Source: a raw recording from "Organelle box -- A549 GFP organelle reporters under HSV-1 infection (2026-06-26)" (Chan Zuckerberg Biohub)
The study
Live A549 human lung adenocarcinoma cells, each well carrying one GFP-tagged organelle marker, are filmed uninfected or with mCherry-tagged herpes simplex virus 1 (HSV-1) at MOI 3. The collection allows organelles and cell state to be compared with and without infection.

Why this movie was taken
It is one of 9 uninfected control fields (well A6) for the CLTA marker, alongside 32 infected fields (wells B6, C6). Top left: GFP-tagged CLTA, marking clathrin-coated vesicles. Top right: label-free phase, reconstructed from brightfield, one plane. Bottom left: the virus's mCherry channel, one plane; no virus was added to this well. Bottom right: Hoechst (DNA), one plane. Spinning-disk confocal, 0.352 µm per pixel. There are only 7 frames, at 0, 3, 6, 9, 12, 15 and 18 h after virus was added to the infected wells, so cells can move, divide or detach unseen between frames. GFP is a maximum projection that may not span the full cell depth. Fluorescence is reduced in size, with gamma 0.7 and fixed contrast; the brightest parts can saturate. Bleaching, drift and focus are uncorrected. Fields of one well may overlap and are not independent replicates. The field was not chosen for its content and may be uneventful.

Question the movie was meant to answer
Without virus, how do the CLTA signal, cell shape and number, and nuclei look over 18 h, and does anything change?

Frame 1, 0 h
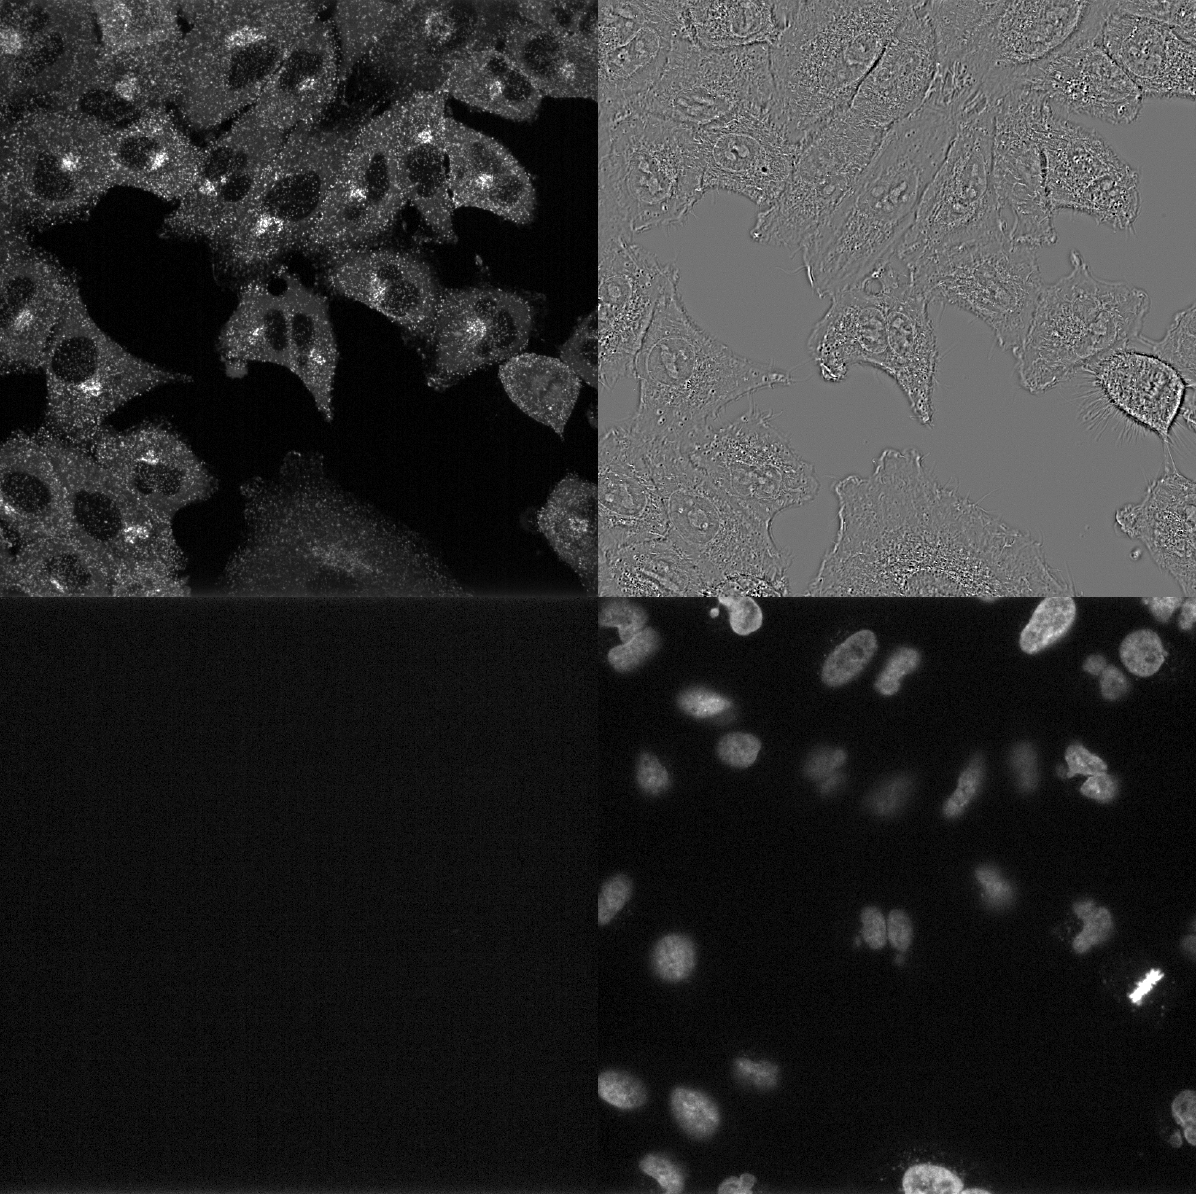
These A549 cells are running clathrin traffic at rest. Clathrin, whose light chain A (CLTA) carries the GFP, assembles coats that bud vesicles inward from the plasma membrane and sort cargo at the trans-Golgi network and endosomes. Both pools show here: scattered puncta, probably surface pits and endosomal coats, and a bright cluster beside most nuclei, where the Golgi and recycling endosomes normally gather. The unassembled protein likely supplies the diffuse haze, while nuclei stay dark.

The cells form a subconfluent epithelial sheet with open gaps, and those at the edges extend pointed or broad protrusions. They are cycling: one rounded cell at the gap holds its condensed chromosomes in an edge-on metaphase plate, anchored by retraction fibres. Its CLTA cluster is gone, consistent with mitotic Golgi dispersal, and faint brighter patches flanking the plate may be spindle-bound clathrin, known from other cells.

Several nuclei are lobed or have small fragments alongside, one cell seems to hold two nuclei, and a very large, dimmer cell spreads below. This variation exists without virus, so it cannot be read as infection damage in the infected wells. No mCherry signal is evident, as expected. The next 18 h test how far growth, movement and culture alone alter this baseline.

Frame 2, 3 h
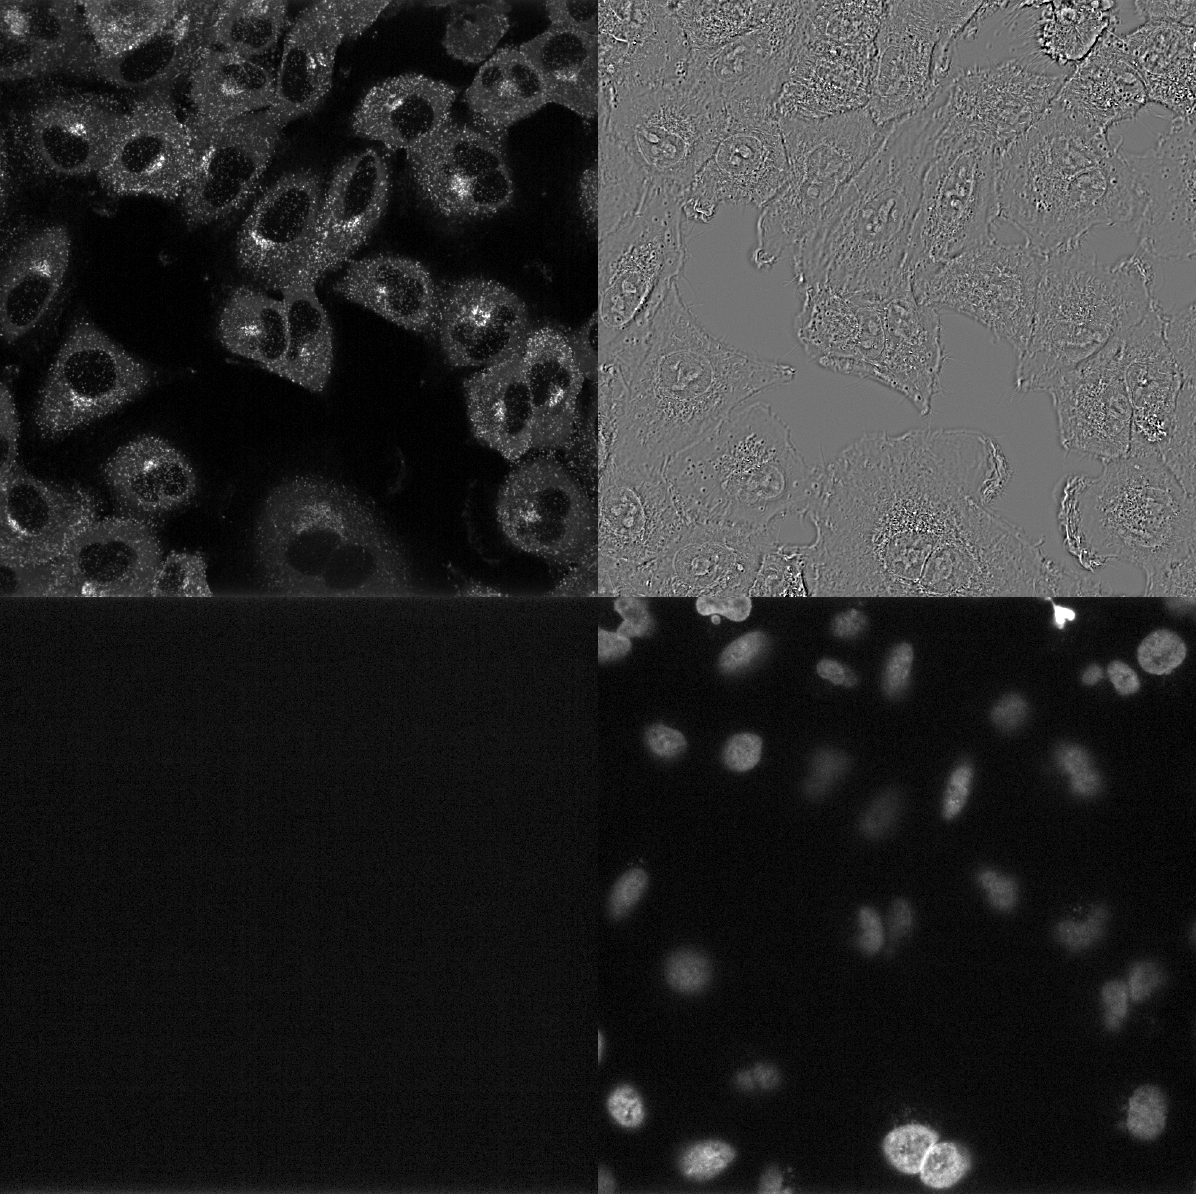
The cells keep proliferating and spreading. In phase, bare substrate falls from roughly 23% to 11% of the field, mostly because cell margins advance. The metaphase cell seen at 0 h has gone; in its place sit two flattened, adjoining cells with smaller interphase nuclei, almost certainly its daughters. Each again has bright CLTA clusters beside the nucleus, consistent with Golgi and endosomal membranes regathering after mitosis. Another cell, at the top edge, has rounded up with intensely condensed chromatin and diffuse CLTA, so it is probably in mitosis, although its irregular DNA leaves the stage uncertain.

A boundary now separates the paired nuclei at the gap's edge. The apparently binucleate cell noted earlier was therefore probably two daughters, each with its own CLTA cluster. The very large cell below does appear to contain two touching nuclei, suggesting past failed cytokinesis or fusion. It and a neighbour push curved, ruffled margins into the gap.

CLTA now fades from thin cell margins that phase shows still spread and in contact, so the gaps look wider in CLTA than they are. Puncta have thinned out over the nuclei as well. The projection therefore probably misses the basal plane, where pits beneath nuclei and margins would lie, rather than clathrin being lost. mCherry remains absent.

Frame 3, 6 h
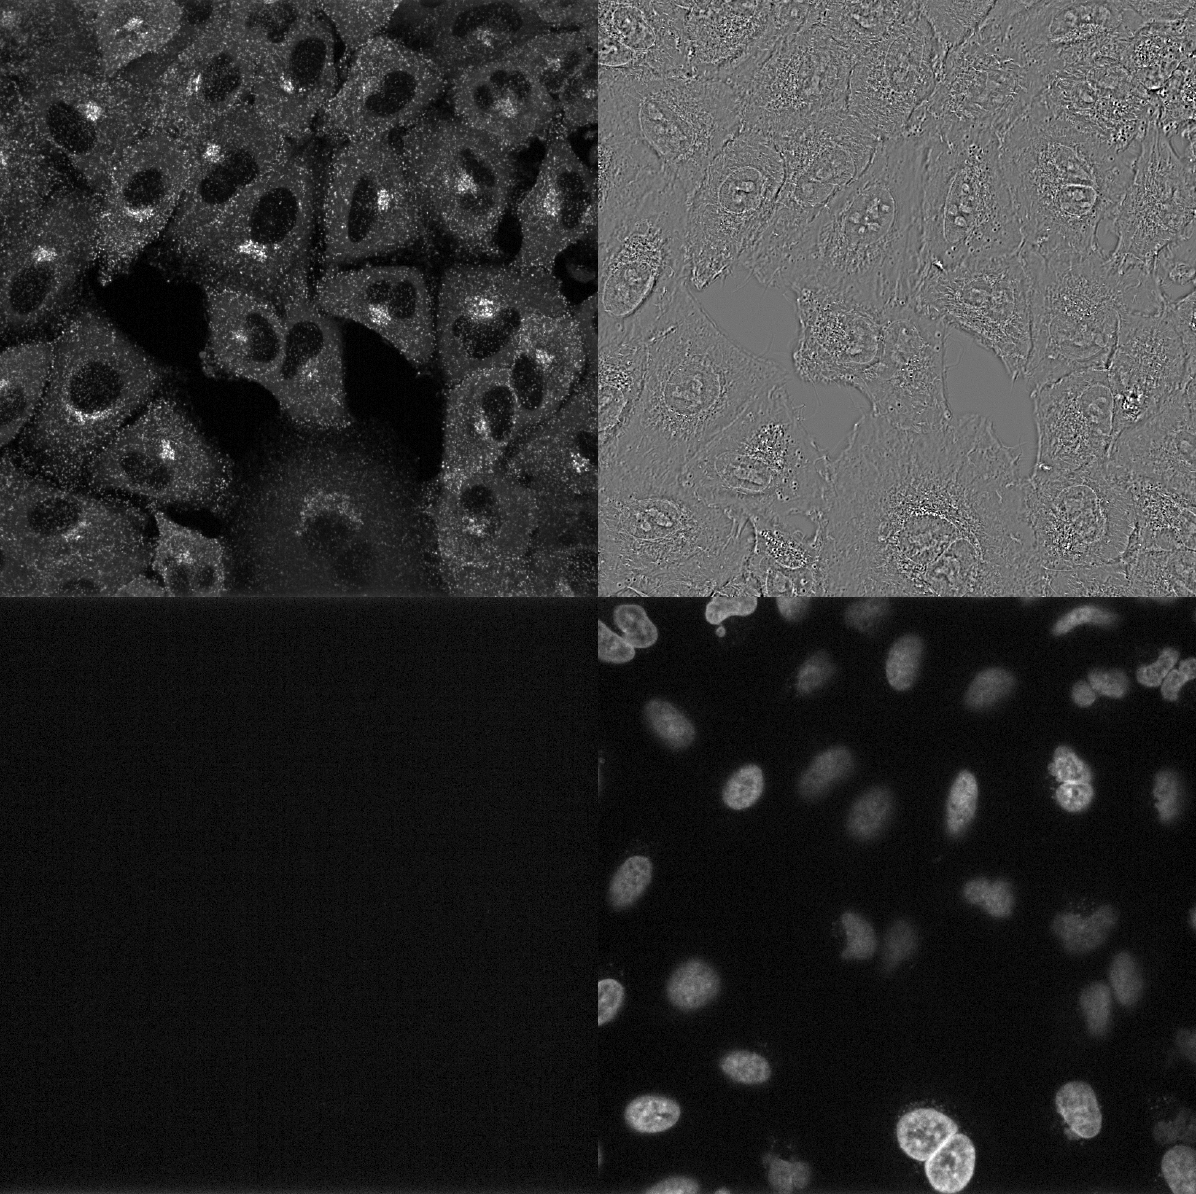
The cells are closing the gap mainly by spreading and crawling, and phase now shows only about 4% of the field bare. The very large binucleate cell has pushed its broad margin up to the pair at the gap's edge, splitting the open space into smaller pockets. The curved ruffles it and its neighbour extended at 3 h are no longer evident, and the neighbour now abuts other cells. Epithelial cells often quieten protrusion on contact, so that may be happening here. Smooth concave margins around the remaining openings suggest cortical tension.

CLTA puncta again reach the cell margins, and they have become somewhat denser over nuclei too. The two recovering together supports the reading that the 3 h fading was mostly a focal difference, with basal pits now back in the projection, although flatter cells could contribute. Compact CLTA clusters persist beside most nuclei, while the large cell keeps a dimmer arc around its two nuclei, so the organization is broadly stable.

The rounded cell with condensed chromatin at the top edge is gone; its fate cannot be traced. mCherry remains absent.

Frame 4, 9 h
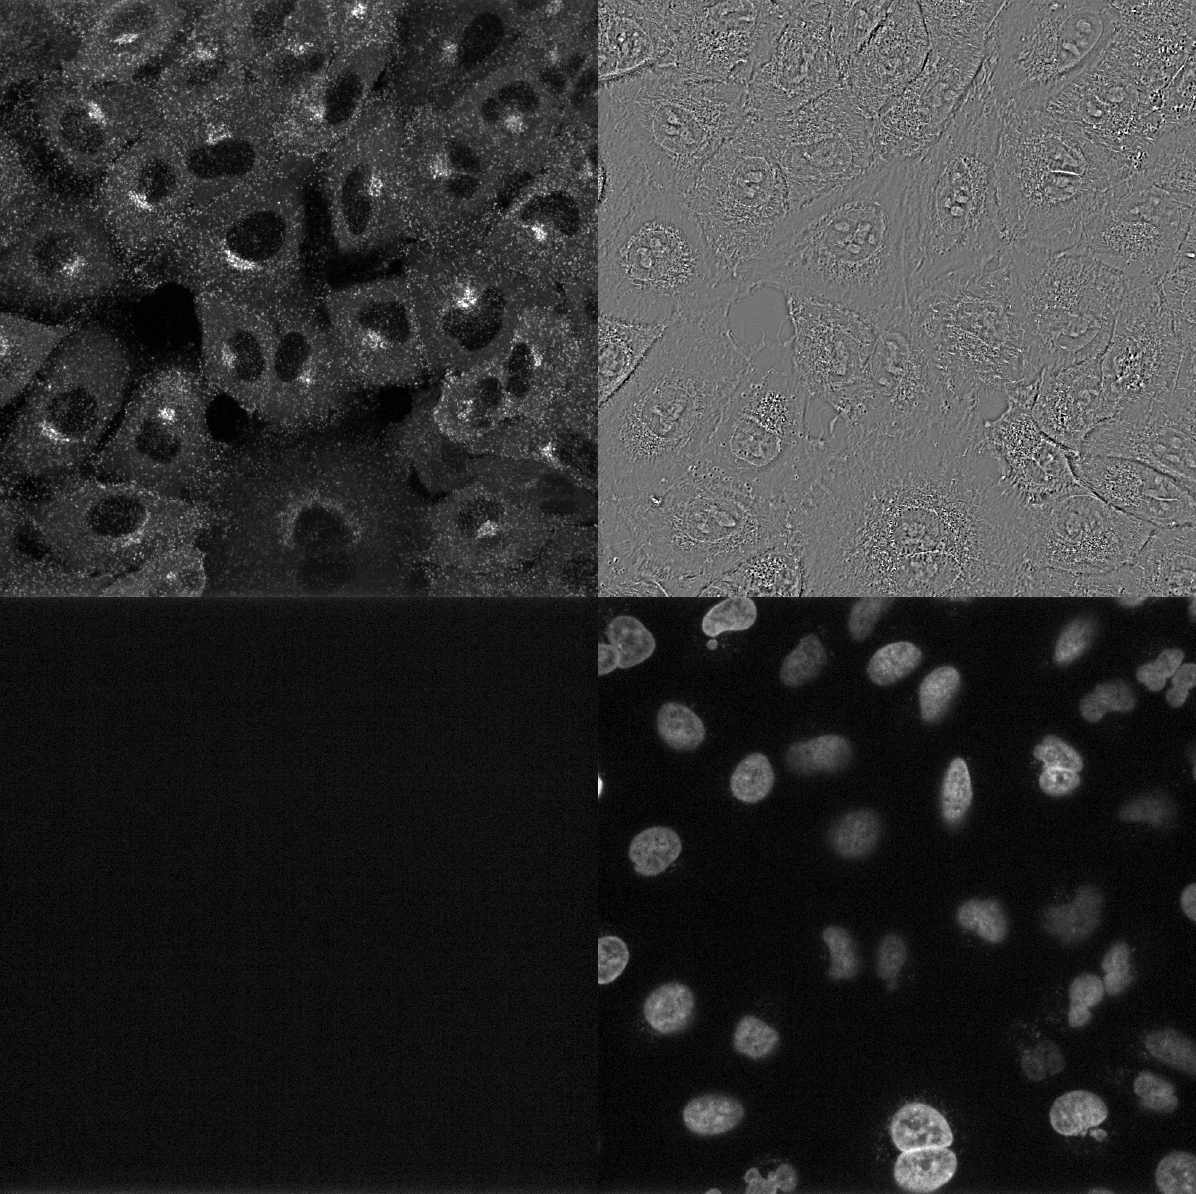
The cells have nearly sealed the gap, turning the sheet almost confluent: only a few small pockets remain where wide openings lay at 6 h. Phase shows thin, finely striated cytoplasm filling the space, so crawling and spreading, probably by actin-driven lamellae, account for most of the closure. No recognisable mitotic figure lies within the field, though divisions between frames could be missed. CLTA stays faint in some of these covered areas, so dark CLTA does not by itself mean bare substrate; thin lamellae may hold little clathrin or lie outside the projection.

A granular cell with a dim, lobed nucleus and weak CLTA now sits beside the closing gap on the large cell's flank. It probably migrated in, but its origin cannot be traced. The large cell's two nuclei have rotated together while staying pressed against each other, supporting its binucleate reading.

Elsewhere, puncta and juxtanuclear CLTA clusters persist, so clathrin organization appears stable despite this rearrangement. mCherry remains absent.

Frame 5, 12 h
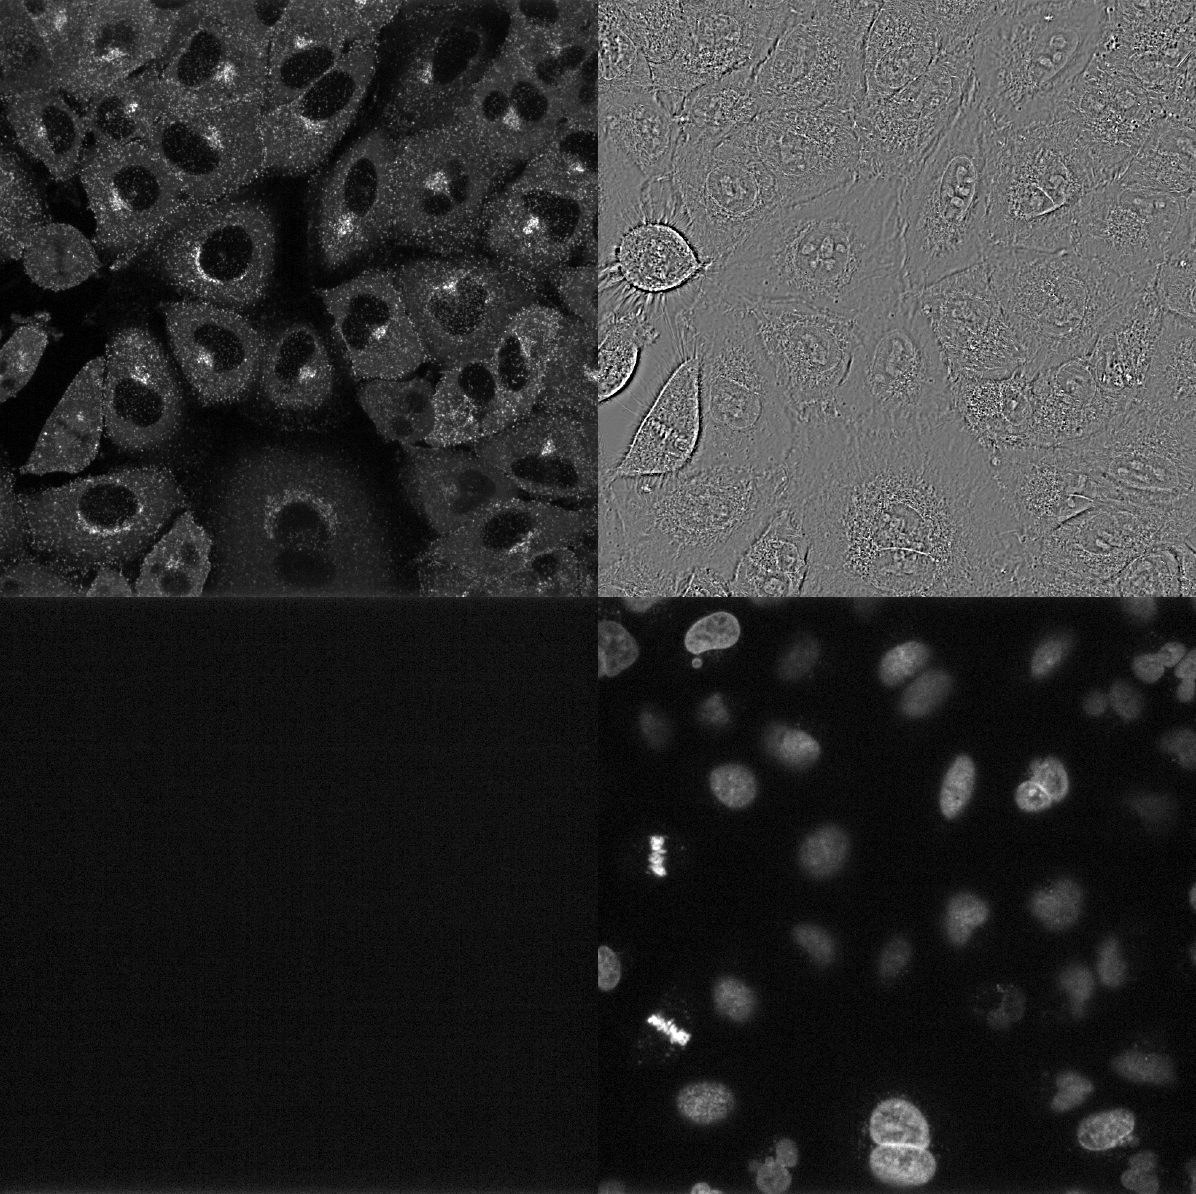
At least two cells have entered mitosis side by side and a third is probably starting, so proliferation continues in the nearly confluent sheet. Two cells that were flat with interphase nuclei at 9 h now carry edge-on metaphase plates. One has rounded up on retraction fibres; the other is still wedge-shaped, its plate set across the long axis, as expected if cell shape orients the spindle. Both lost their large juxtanuclear CLTA cluster, consistent with mitotic dispersal of Golgi and endosomal membranes. Just beside the wedge-shaped cell, a flat cell's large nucleus has turned finely granular and lost the nucleoli that phase showed at 9 h, while its CLTA forms a broad arc around it; this is probably prophase. Nearby, two small nuclei flank the former position of one larger nucleus, so another division may have finished unseen.

Rounding by the mitotic cells, with a raised interphase cell next to them, probably helped reopen a little bare space, while elsewhere spreading closed the remaining pockets. The granular cell has shifted into one such pocket; its nucleus is slightly fainter, which could mean decline or focus.

CLTA has again faded from thin margins that phase shows intact, and puncta are again sparser over nuclei, as at 3 h, so a projection missing the basal plane remains the likelier cause. mCherry stays absent.

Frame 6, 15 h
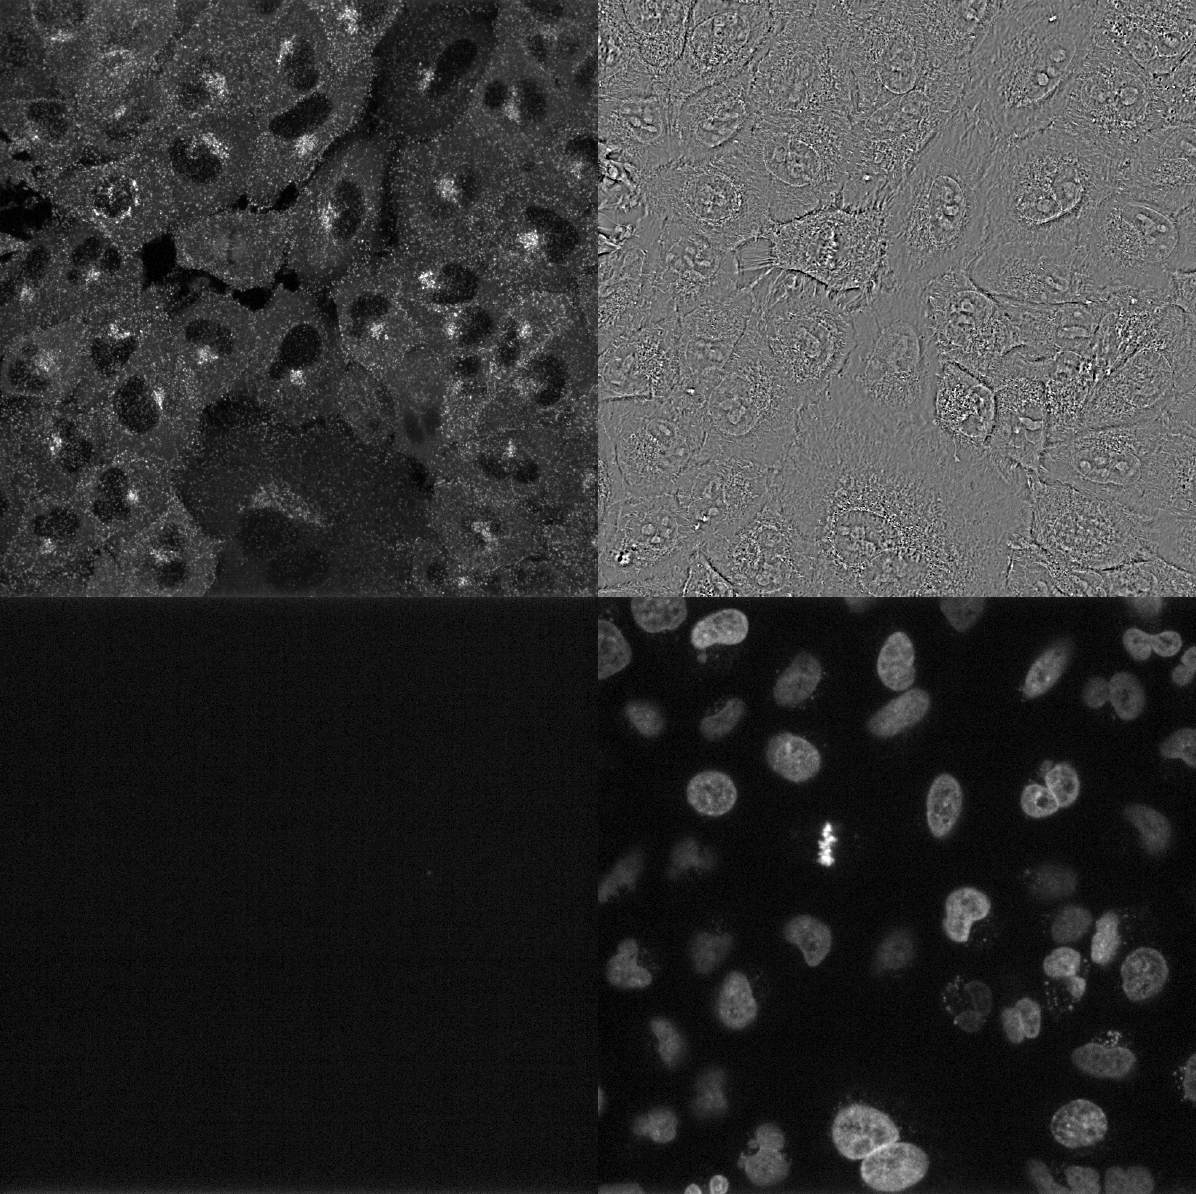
The cells are still dividing while the sheet closes. Where two metaphase cells stood at 12 h there are now several flat cells with small interphase nuclei and compact CLTA clusters; both divisions almost certainly finished, though the daughters cannot be paired with confidence. The neighbouring cell whose large nucleus had turned granular has divided too: two or more nuclei of about 100 µm² lie around the place of that one of about 180 µm². The spreading daughters probably refilled most of the bare space that rounding had opened.

A central flat cell has now entered metaphase, drawing inward on retraction fibres and leaving slits around it. Its CLTA crescent has dispersed, with faint bright patches flanking the plate, possibly spindle clathrin. The crescent wrapped its nucleus at 12 h, and another cell's compact cluster has now broken into a ring around an enlarged, round nucleus. In other cells the Golgi ribbon is unlinked in G2 [PMC9263219], so that cell may divide next.

Puncta again reach the margins and are denser over nuclei, supporting focus as the cause of the 12 h fading. The binucleate cell's paired nuclei have turned again. Hoechst-positive specks near several nuclei could be dye in organelles or DNA fragments. A lone mCherry speck gives no sign of infection.

